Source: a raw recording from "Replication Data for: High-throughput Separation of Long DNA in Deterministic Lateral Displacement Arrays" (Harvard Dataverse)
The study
The authors drive purified, dye-stained DNA of different lengths by pressure through PDMS micropillar arrays that sort by size, and test how length, concentration and flow speed affect its path. There are no cells or enzymes; transport is passive.

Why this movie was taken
It is one of several 100x close-ups at different pressures, made to view individual molecules. Phage T4 DNA (166 kbp, 0.01 µg/mL) flows left to right at a listed 20 mbar, about 90 µm/s mean speed in the gaps, in 5x TE with 3% beta-mercaptoethanol and Pluronic, at 22 °C. Grey is widefield fluorescence of an intercalating YOYO dye on DNA. Pillars are unstained (pitch about 18 µm, gaps 2.8 µm, row shift 1/50). Records disagree on where in the array this view lies. Scale about 0.16 µm/pixel (inferred), so the field is about 82 by 30 µm. 600 frames, 16 ms apart, exposure 3 ms, 110.40 to 120.00 s of a 120 s recording, chosen for most passing DNA. Flow start is unknown. Frames are smoothed, with fixed contrast; brightness is not comparable between movies.

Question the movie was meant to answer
What shapes do single long DNA molecules take as they pass the pillars at this flow speed, and do these change along the way?

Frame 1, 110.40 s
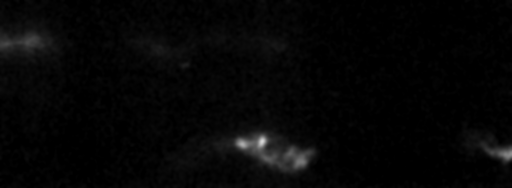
The system is single T4 phage DNA molecules, each a 166 kbp flexible chain roughly 56 µm long if pulled straight (longer with dye), carried passively through a forest of pillars. At rest, entropy folds such a chain into a coil a few micrometres across, similar to the 2.8 µm gaps. Flow past pillars shears and stretches it, while thermal motion pulls it back. In other work T4 DNA takes around a second to recoil, whereas crossing one 18 µm pitch here should take only a few tenths of a second, so molecules probably reach each gap still deformed by the last. The movie probes which shapes result, and whether they change along the way; shape matters because it sets a chain's effective size for sorting.

Transport is presumably already under way. One DNA, or possibly two overlapping, spans about 13 µm as a lumpy, partly opened body, with compact knots of YOYO signal upstream, a looser folded mass downstream and a faint trailing strand. It is neither a round coil nor fully extended. Another molecule is at the downstream edge of the same lane, with about 25 µm of empty lane between the two, and dim, probably out-of-focus DNA follows a lane about one pitch away. A single frame cannot show velocity or shape change.

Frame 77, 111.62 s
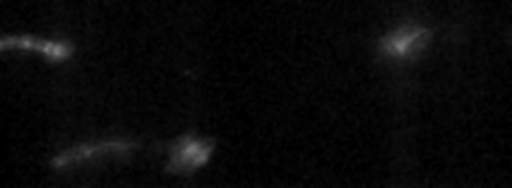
The flow carries T4 DNA downstream while repeatedly reshaping it. The partly opened molecule in the lower lane (or two overlapping) first packs, its front stalling as the rear closes in to leave a bright body of about 8 µm at 110.48 s. It then unravels to about 35 µm by 110.80 s: its leading strand runs ahead at roughly 100 µm/s while the mass behind lags. By 111.22 s the part still in view has bunched up again, though its front has left the field, so full recoil cannot be claimed.

The dim molecule one lane over repeats a cycle, its bright part compact at 110.80, 111.22 and 111.62 s and elongated in between. It covers about one pitch per 0.4 s, near 45–50 µm/s, supporting the earlier crossing-time estimate. Probably flow speeds up into each gap and draws the chain out, then slows in the wider space beyond, so the rear catches up. This is faster than T4's usual relaxation, suggesting flow-driven compression rather than entropic recoil alone.

New DNA enters both lanes; the lower arrival shows a compact body and a trailing strand, possibly two molecules.

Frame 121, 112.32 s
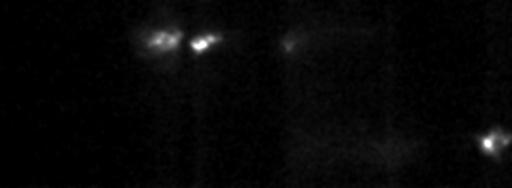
The pillar array reshapes each T4 molecule differently, even within one lane. The bright upper-lane chain is compact at 111.86 s, draws out to about 14 µm at 111.97 s, then packs into a dense 4–6 µm rod by 112.08–112.21 s. This repeats the earlier gap-linked stretch and compression, again too quickly for entropic recoil alone. The lower compact molecule follows the same rhythm only weakly: it travels about 48 µm at roughly 70 µm/s, opening into short parallel strands of 8–9 µm at 111.73 and 111.95 s and otherwise staying near 5–7 µm. Strong stretching at each gap is therefore not universal.

The lower trailing strand falls further behind and blurs, supporting two separate molecules. In the upper lane, dim DNA pulls ahead of the bright chain, probably another molecule, while a newcomer at about 90 µm/s closes most of a 22 µm separation. Neighbours probably ride at different depths or distances from the pillars, and so in faster or slower streams; the pulsing of flow at gaps also contributes.

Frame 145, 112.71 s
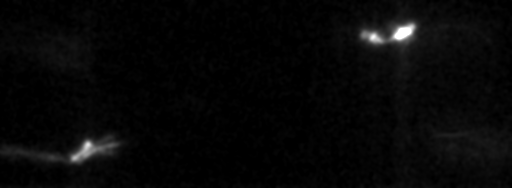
The upper-lane T4 molecules close their remaining gap: as the front chain packs into a compact body by 112.45 s, the rear one opens into roughly parallel strands about 7 µm long, probably folds or loops of one chain. By 112.52 s they overlap in a dense 4–5 µm mass, which slows to about 40 µm/s. By 112.64 s the pair has drawn out to about 13 µm, a bright head racing ahead of a thin beaded tail, then shortens to about 9 µm. Stretching thus coincides with acceleration, supporting the earlier gap-driven cycle. Simple overlap in projection, brief contact and entanglement cannot be told apart, so individual identities are lost here.

Dim lower-lane DNA narrows to a V-shaped fold, then leaves only a thin strand in view. A newcomer behind it bunches to 5–6 µm, then splays forward into several strands, suggesting internal folds. Its dim trailing strand may be a second molecule.

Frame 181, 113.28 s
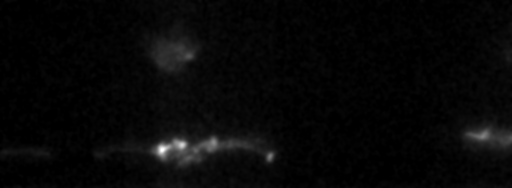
The pillar array keeps stretching and repacking each T4 molecule at its own pace. In the lower lane the leading molecule alternates between about 6 µm (112.80, 113.00 s) and a roughly 10 µm dumbbell (112.90, 113.09 s) while moving at about 110 µm/s. Its compact states lie about 20 µm apart, close to one pitch, strengthening the gap-linked cycle.

Behind it, a thin strand reaches the leader's rear at 112.90 s, but a clear gap of about 12 µm opens by 113.00 s, supporting separate molecules. This follower spans 30–35 µm in a wavy, knotted path, the longest in-view shape since the opening unravelling, though it may be several chains. Its front creeps at about 40 µm/s while rear masses catch up, piling into a folded body by 113.28 s. Probably the front sits in slower fluid or brushes a pillar.

The upper pair stretches to about 17 µm before leaving, its lagging end re-bunching. Dim, out-of-focus DNA there contracts from about 17 to 8 µm at about 40 µm/s.

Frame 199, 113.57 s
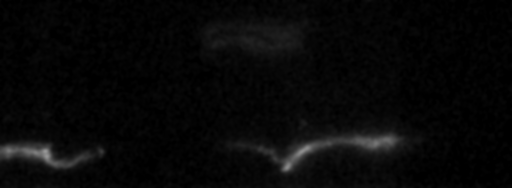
The large lower-lane DNA is now caught at one slow spot while the flow pulls the rest of it past. Its leading knot, creeping earlier, almost stalls, moving only 2–3 µm in 0.29 s. The bright mass behind catches up and piles into a triangular tangle of loops by 113.43 s, then pays out downstream at roughly 115 µm/s. By 113.57 s a smooth arm about 19 µm long, near one pitch, leads from a sharp V, with a thin arm still trailing upstream. This supports the pillar explanation: part of the chain probably sits in near-stagnant fluid beside a pillar, or drags on its wall, while faster gap flow stretches the rest. Several chains remain possible.

A newcomer in that lane bends into a similar dip about 36 µm upstream, roughly two pitches, suggesting the array sets where these kinks form.

The dim neighbour tilts, then opens from about 8 to 16 µm as parallel strands, speeding up as it stretches, so internal folds apparently survive the extension.

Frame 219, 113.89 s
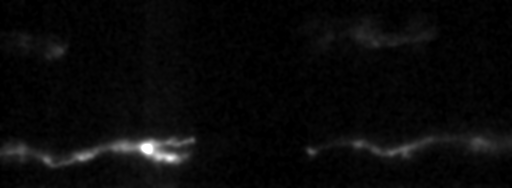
The flow now draws the long lower-lane DNA out over more than one pitch, while its rear clings to the slow spot. The rear knot creeps about 4 µm (near 13 µm/s) as the front leaves at roughly 100 µm/s, so over 32 µm is stretched out. The trailing arm shortens into the knot by 113.78 s, as if slack were being pulled through, so the knot is dragging rather than firmly pinned.

The newcomer's rear piles into a looped, branched tangle in its dip by 113.73 s while its front slows; it then pays out over an arch and repacks by 113.89 s into a dense knot with two forward prongs, possibly loops or separate chains.

Dips and slow points recur about every 18 µm, and the dim upper chain's rear also lags level with the lower chain's V. Probably DNA arches over each unseen pillar and sags into the slower fluid between successive pillars. That upper chain lengthens to about 20 µm, and another dim one follows.

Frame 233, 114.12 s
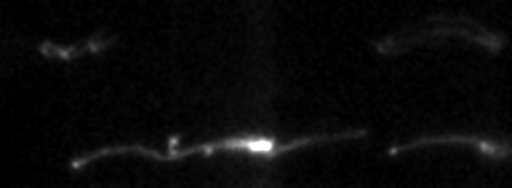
The flow now pulls the newcomer out into the longest shape fully in view, about 46 µm or some two and a half pitches, while its dense knot stays folded. Of its two prongs, one races ahead at about 150 µm/s, while the other barely advances and is swallowed by the oncoming knot by 114.01 s. The knot slows to about 35–50 µm/s in the dip, then crosses the next arch at over 100 µm/s. Such a bright knot on so long a span makes several chains more likely, though one partly folded T4 cannot be excluded.

A small hook runs from the rear to the next dip, outpacing the tail end (about 40 µm/s). It is probably a loop or hairpin carried in faster fluid, or a second molecule.

The leader's rear knot leaves its slow spot, averaging near 55 µm/s, confirming temporary drag rather than firm pinning. The newcomer's front closes their separation from 18 to 4 µm. The dim upper chain arches in parallel strands, keeping its folds.

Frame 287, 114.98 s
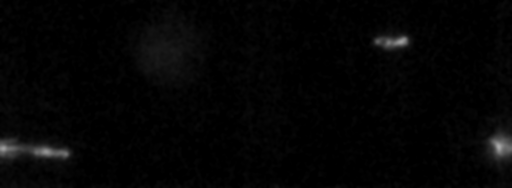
The flow now loosens the newcomer's dense knot, not steadily but with the pillar rhythm, while carrying the whole assembly out of view. The knot crawls at about 40 µm/s in its dip, where a branched loop appears at its rear by 114.26 s, probably the earlier hook having caught up. Its front then leaves at roughly 120 µm/s, drawing the mass over the next arch to about 14 µm by 114.37 s. It repacks to about 10 µm in the following dip at 114.43 s, then spreads into two masses about 14 µm apart by 114.55 s, joined by bright strands. Slack is therefore pulled from the folds, though separating chains remain possible. The rear averages about 77 µm/s, bunching briefly, so nothing stays pinned.

The upper chain gives the clearest gap-linked cycle yet: 14 µm, 9, 14, 7, 13, then 5–6, with compact states 15–20 µm apart and a mean speed near 60 µm/s. It ends compact, so stretching here is reversible, not cumulative.

Behind it, strongly defocused DNA, its shape unreadable, drifts at only about 30–35 µm/s, supporting slower flow at another depth, probably near the floor or roof. New lower-lane DNA enters partly extended.

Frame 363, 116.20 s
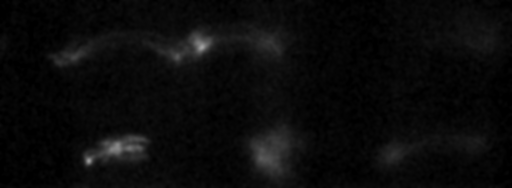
The flow now unwinds one T4 assembly progressively across successive pillars: parts of it still bunch, but the whole never repacks. The lower-lane chain lengthens from about 21 µm at 115.19 s to 27 µm, pauses while its front stalls and gathers into a bright 7 µm mass in a dip at 115.41 s, then stretches to 36 and about 41 µm by 115.70 s. Its front averages roughly 95 µm/s, its rear only 45–65 µm/s. Parallel folds at its front give way to a single thin strand by 115.80 s, suggesting that stretching has pulled out slack. By 115.99 s the thin strand has moved well ahead, leaving dim, defocused DNA that is probably the lagging rear knot, so this may have been two molecules.

The upper arrivals pass from a compact V to a 19 µm arch and back to a dense mass, then form a 37 µm arched train, probably of several chains. Kinks and lagging ends in both lanes again recur about one pitch apart. A lower newcomer, compact with a bright knot at 115.99 s, fans into parallel strands while its knot lags in the dip.

The strongly defocused upper cloud averages nearer 40 µm/s, while a second one enters the lower lane at about 55 µm/s.

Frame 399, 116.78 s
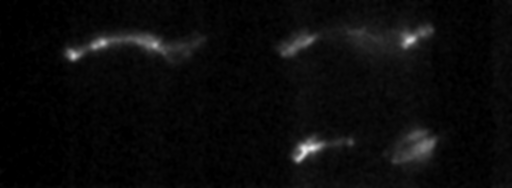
The array now imposes the same stretch-and-pack rhythm on several T4 molecules at once. By 116.68 s compact DNA in both lanes sits nearly level in two successive dips, about 17–18 µm apart. The lower newcomer shows how: entering a dip its front slows first and the tail piles in (116.30 s). It packs to 6 µm, then its front leaves first, stretching parallel strands to about 9 µm. It repacks roughly one pitch on, moving near 75 µm/s over the arch but under 40 in the dip.

The lower-lane cloud ahead of it, now about 40 µm/s, opens from a blur into 12–14 µm of parallel strands and repacks, so it is folded DNA too, probably nearer the focal plane now.

The upper train divides by 116.39 s, leaving an 8 µm dark gap, which supports separate chains, although the rear piece reaches the front one again by 116.54 s. Behind it, a new assembly stretches to 25 µm; its knot creeps near 10–15 µm/s, then disperses as beads along the next arch, probably several folds or chains paying out.

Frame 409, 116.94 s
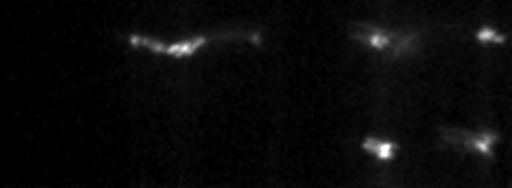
The array has now brought nearly all the T4 DNA in view through the same phase: bright masses collect in dips about 16–18 µm apart, level across both lanes. Because the molecules differ in size and brightness, this favours pillar-set flow over individual chain recoil as the cause of packing.

The lower chain shows the cycle resolved in time. Its dense rear leaves the dip at only about 40 µm/s, its signal spreads evenly along the arch by 116.86 s, then gathers at the front, which slows to about 35 µm/s while the rear sweeps in at roughly 85 µm/s. It shortens from about 10 to 5 µm, so the DNA is probably redistributing along its folds rather than travelling as a fixed knot. Its downstream neighbour, at a different phase, stretches from 7 to about 11 µm before its front packs and dim parallel strands trail behind.

The upstream assembly stays near 21 µm but sags from arch to V as its beads pile into the dip. Another upper-lane body overtakes dim, probably out-of-focus DNA and overlaps it, so contact is uncertain.

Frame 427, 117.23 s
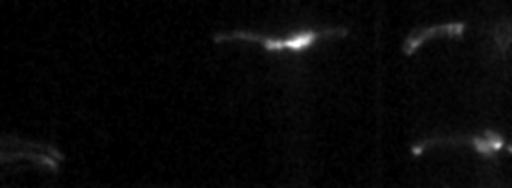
The array now moves T4 DNA along like a wave. The upstream assembly stays about 19–21 µm long, close to one pitch, while its bright mass leaves one dip, spreads almost evenly over the arch by 117.04 s and gathers in the next dip by 117.13 s. The mass covers about 15 µm at near 80 µm/s, then slows to about 35, although both ends average near 48 µm/s. This supports DNA redistributing through folds, but one chain passing another remains possible.

Downstream, the two compact bodies leave their level dips differently. The lower stretches from about 4.5 to 15 µm: its parallel strands repack ahead, while a tail bead creeps near 20 µm/s on a thin strand. The upper opens only to about 10 µm, so each chain's folding or path probably modifies the shared flow rhythm. Its dim partner pulled away, so their overlap was no lasting entanglement.

A dim newcomer, also in parallel strands, slows as its front enters a dip.

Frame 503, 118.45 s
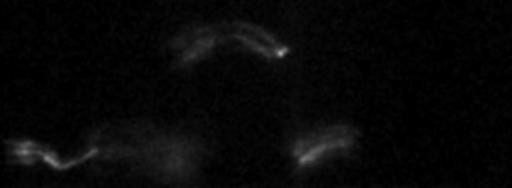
The array again shapes its DNA by position, and a chain that bridges two dips does not repack as a whole while it does so. The lower newcomer repeats the cycle: its dim front slows in a dip as the bright rear catches up, packing by about 117.46 s. It opens to about 16 µm over the next arch at 117.62 s, packs into a 6–7 µm triangular mass at 117.84 s, opens into 10–12 µm of parallel strands, repacks by 118.24 s about one pitch on, and opens again, averaging near 40–45 µm/s.

The upper newcomer stays 19–28 µm long in parallel strands. Because it spans more than one pitch, its front can slow in one dip while its rear still crosses the last arch. Its V holds position between 118.04 and 118.24 s as DNA slides through, supporting bends set by pillars.

The departing assembly's mass packs to about 4 µm by 117.44 s, then spreads as beads along an arch.

A new defocused cloud's front advances at roughly 55–80 µm/s, outpacing an in-focus strand behind it, so defocused DNA is not always slow.

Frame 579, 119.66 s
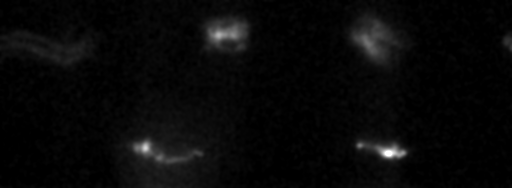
The pillar array shows here that one T4 molecule's shape is not fixed by its length. The lower-lane strand, about 14 µm long, nearly halts at its front in a dip while its rear sweeps in at roughly 70 µm/s, packing it into a brilliant 3–4 µm knot by 118.85 s. Its front then leaves at about 80 µm/s while the rear barely moves, drawing it back to 17 µm. In the next dip it only bends into a V with a trailing strand, yet it shortens again to about 8 µm by 119.66 s, two pitches from the first knot. Internal folding, or which part reaches the slow fluid first, probably decides how fully it repacks.

The upper chain, 19 µm at first, gathers into one dip and packs to 8 and later 6 µm, so even a chain that had bridged two dips can repack.

Two defocused upper clouds travel at roughly 60–75 µm/s and gain visible folds by 119.66 s, probably by drifting toward focus.

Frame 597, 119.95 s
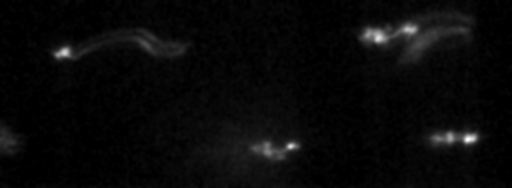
The flow carries the T4 DNA through another stretch-and-pack cycle, and the packing is reversible. The leading lower chain goes on packing: its front crawls near 15 µm/s while its rear arrives at about 40 µm/s, closing it to 4–5 µm by 119.81–119.86 s before it reopens to about 8 µm. Its follower shifts signal from rear to front over one arch, shortening from about 11 to 8 µm.

The central upper chain packs into a brilliant 4–5 µm knot, then its front shoots out at roughly 150 µm/s while its rear trails near 40, giving about 13 µm before it shortens again. It overlaps slower DNA ahead, which opens into parallel strands; contact is uncertain.

The upstream chain slides through a V that stays put for about 0.2 s, and another bend forms nearly one pitch on. Its parallel strands survive 22–27 µm of extension, so it is probably still folded, with a knot at its rear.

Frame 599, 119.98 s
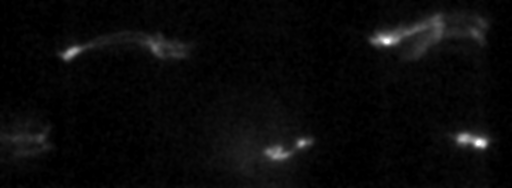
The array is packing and stretching its T4 molecules at the same instant, depending on where each sits between pillars. The leading lower chain shortens from about 8 to 6 µm as its front slows to roughly 50 µm/s, sinking toward a dip, while its rear rushes in at about 130 µm/s. Its follower keeps its 8 µm length, with a folded mass in one dip and a thin link to the bead climbing the next arch.

The central upper chain stretches again, from about 9 to 12 µm: its front spreads into the slower DNA ahead, making them inseparable in projection, while its bright rear stays folded. The upstream chain's front nearly stalls and its strands bunch at the bend, probably the start of packing. An arriving lower molecule shows parallel strands, so it too is folded.

Over 0.03 s these speeds are rough, but they fit reversible, pillar-set deformation rather than cumulative stretching.

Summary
T4 DNA molecules are passive, flexible chains: uneven flow around the pillars pulls their parts apart or together, while thermal motion favours a coil. From 110.40 to 111.62 s one assembly packed to about 8 µm, then unravelled to about 35 µm, while a neighbour alternated between compact and elongated about once per 18 µm pitch. Between 113.28 and 114.12 s a rear knot dragged at a slow spot as its front ran ahead, and the next assembly reached about 46 µm. Most chains kept cycling: fronts slowed in dips, rears piled in, and fronts left first over the next arch. One upper chain cycled repeatedly and was compact at 114.98 s. By 116.94 s packed DNA lay level in both lanes, and around 117.23 s signal moved from rear to front like a wave. Cycling continued to 119.98 s. Averaged over the movie, dips and arches stay fixed about 17.5 µm apart, level in both lanes; DNA moves at about 40 µm/s in dips and 90–110 µm/s over arches. In a slower movie of this device (3.5 mbar), where pillar outlines show, DNA arches over the pillars and sags into the spaces between them. Packing took about 0.1–0.3 s, faster than T4's usual recoil, and its positions match this speed pattern, so flow probably drives it.

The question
The movie answers partly. It clearly shows that shapes are varied and changing: compact rods and knots of 3–6 µm (114.98, 118.85 s), dumbbells and beads on thin strands (117.23 s), V-bends, and arches of parallel strands (119.98 s). Several bodies stretch and repack about once per pitch, so change within a pitch is strong and often reversible. I saw no general trend to longer or shorter chains over the four to five pitches in view, though a few assemblies kept stretching until they left. Longer forms (113.28 s, about 41 µm at 115.70 s, and 46 µm at 114.12 s) may be several chains. The movie cannot show change along the whole array, because its location is uncertain, nor, alone, the effect of pressure. Unseen pillars, overlap and defocus also limit single-molecule identification. On average the DNA sags toward the same side of each lane, as if riding along one row of pillars. This would suit molecules being displaced by the array, but the view spans under five of the fifty rows needed to tell.

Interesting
First, parallel strands persist through extension (113.57, 117.23, 119.98 s). Chains may keep hairpins or loops from pitch to pitch, so effective size could depend on folding history as well as length. I am moderately confident; overlapping chains could look similar. End-labelled DNA at lower concentration would reveal folds.

Second, signal often shifts from rear to front while the ends advance steadily (116.86–117.13 s). DNA may be feeding through its own folds. The shift is clear, but the mechanism is uncertain, since one chain could overtake another. Sparse two-colour molecules, or sequence-specific tags along one chain, would separate these.

Third, one knot nearly stalled at 113.28–113.89 s, at about 11 µm/s in a dip where DNA usually moves near 40, and then moved on, and following DNA closed up behind slow bodies. Temporary drag could gather chains and favour entanglement. The slowing is clear, but wall contact and entanglement are guesses. Imaging pillars alongside two-colour DNA, at several dilutions and Pluronic levels, would test whether slowing follows pillar contact and whether pairs stay together.

